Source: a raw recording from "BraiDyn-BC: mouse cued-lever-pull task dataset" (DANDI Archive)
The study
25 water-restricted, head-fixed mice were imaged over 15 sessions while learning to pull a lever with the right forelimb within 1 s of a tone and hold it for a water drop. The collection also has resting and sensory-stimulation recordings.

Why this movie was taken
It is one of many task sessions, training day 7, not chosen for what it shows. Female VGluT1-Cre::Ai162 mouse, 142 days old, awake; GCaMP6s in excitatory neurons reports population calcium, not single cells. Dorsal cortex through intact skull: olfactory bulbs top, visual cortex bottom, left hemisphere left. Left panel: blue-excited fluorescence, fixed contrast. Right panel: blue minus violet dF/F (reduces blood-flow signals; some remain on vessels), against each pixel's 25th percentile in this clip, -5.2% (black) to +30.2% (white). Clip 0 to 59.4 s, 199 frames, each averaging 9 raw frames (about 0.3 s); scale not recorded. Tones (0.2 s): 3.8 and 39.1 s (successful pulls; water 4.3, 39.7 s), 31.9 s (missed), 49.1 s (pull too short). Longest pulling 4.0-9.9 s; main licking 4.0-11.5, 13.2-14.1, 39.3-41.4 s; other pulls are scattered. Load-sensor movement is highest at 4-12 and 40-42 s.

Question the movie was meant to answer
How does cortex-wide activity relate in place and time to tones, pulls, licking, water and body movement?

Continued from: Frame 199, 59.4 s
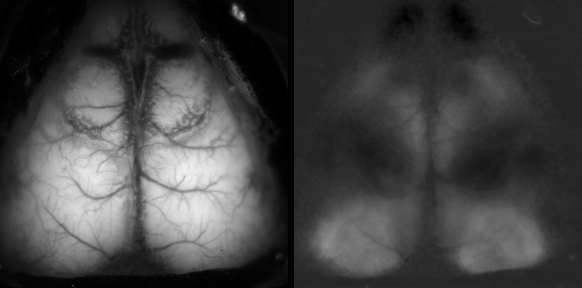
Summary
Excitatory neurons in dorsal cortex work as linked, mostly bilateral networks that take turns, probably through shared thalamic, callosal and arousal drive. Four recurring patterns appear. In a sensorimotor state, both limb domains fired with lateral frontal cortex: throughout the first rewarded trial (4.2-11.7 s), at 39.6-42.3 s, around the failed pull (49.5-50.4 s), and around uncued pulls with licking at 18.0-19.5 and 54.3-55.5 s. In a visual state, both visual regions fired volleys that mostly rose within 0.3 s, at 3.0, 14.4, 22.2, 27.0, 57.6 and 58.8 s among others. In a frontal-lateral state (17.7, 29.7, 32.1, 37.2 and 54.0 s), medial frontal cortex fired with lateral, probably whisker, cortex while the limb domains lagged. In lulls, as at 2.7, 25.8 and 51.6 s, firing fell across most areas. The broad event at 24.0 s was visual-weighted and differed from the frontal ones. GCaMP6s smooths these events, so firing changed faster than the signal.

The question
Partly. Limb cortex relates best to movement: its activity followed the load sensor (correlation near 0.75), outlasted the long pull and the licking, and was strong during uncued pulls. The left domain led in the second rewarded trial (about 19% against 15%), after the 45.2 s pull, and around the failed pull, as crossed control of the right forelimb predicts; the sides were nearly equal in much of the first trial, and the right led at 18.3-19.5 s. Visual firing did not follow body movement. The midline vessel signal tracked licking, appearing in every main lick bout and hardly at all for pulls without licks, so it should not be read as firing. The olfactory bulbs peaked about a second after several movement bouts. No distinct tone or water response can be isolated: a frontal surge began within 0.5 s of the missed tone, but very similar maps arose without tones, and water arrived amid pulling and licking. Four tones and 0.3 s averaging cannot separate these causes.

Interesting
1. Visual volleys often occur without a tone, pull or lick, and at least nine volley times carry a tiny brain shift in the same direction. Similar volleys and shifts occur in this mouse's resting recording, so the task is not required. A blink, gaze shift or twitch, or arousal behind it, could link them; saccades drive mouse visual cortex partly through the pulvinar (PMC9534749). The association is clear, the cause is not. Test with eyelid and pupil video, a light monitor and recordings in darkness.

2. Visual cortex was active before all three tones that drew pulls, while the missed tone met a near-baseline cortex. Visual activity is that high about 30% of the time, so three matches are suggestive only. Test by predicting outcome from pre-tone maps across sessions, then triggering tones on chosen states.

3. The frontal-lateral pattern appeared at 17.7 and 54.0 s, with the limb domains still quiet, just before or at the start of uncued pull and lick bouts, but also at 29.7 and 37.2 s without one. It may be a whisking or orofacial network, because the frontal area innervated by whisker sensory cortex can initiate whisking (PMC5196025). Confidence is moderate for the pattern and low for its meaning. Test with whisker and face video. Epileptiform activity, known in some other GCaMP6 lines as large, stereotyped events (PMC5604087), seems less likely because the broad maps differ, but needs field-potential recordings to exclude.

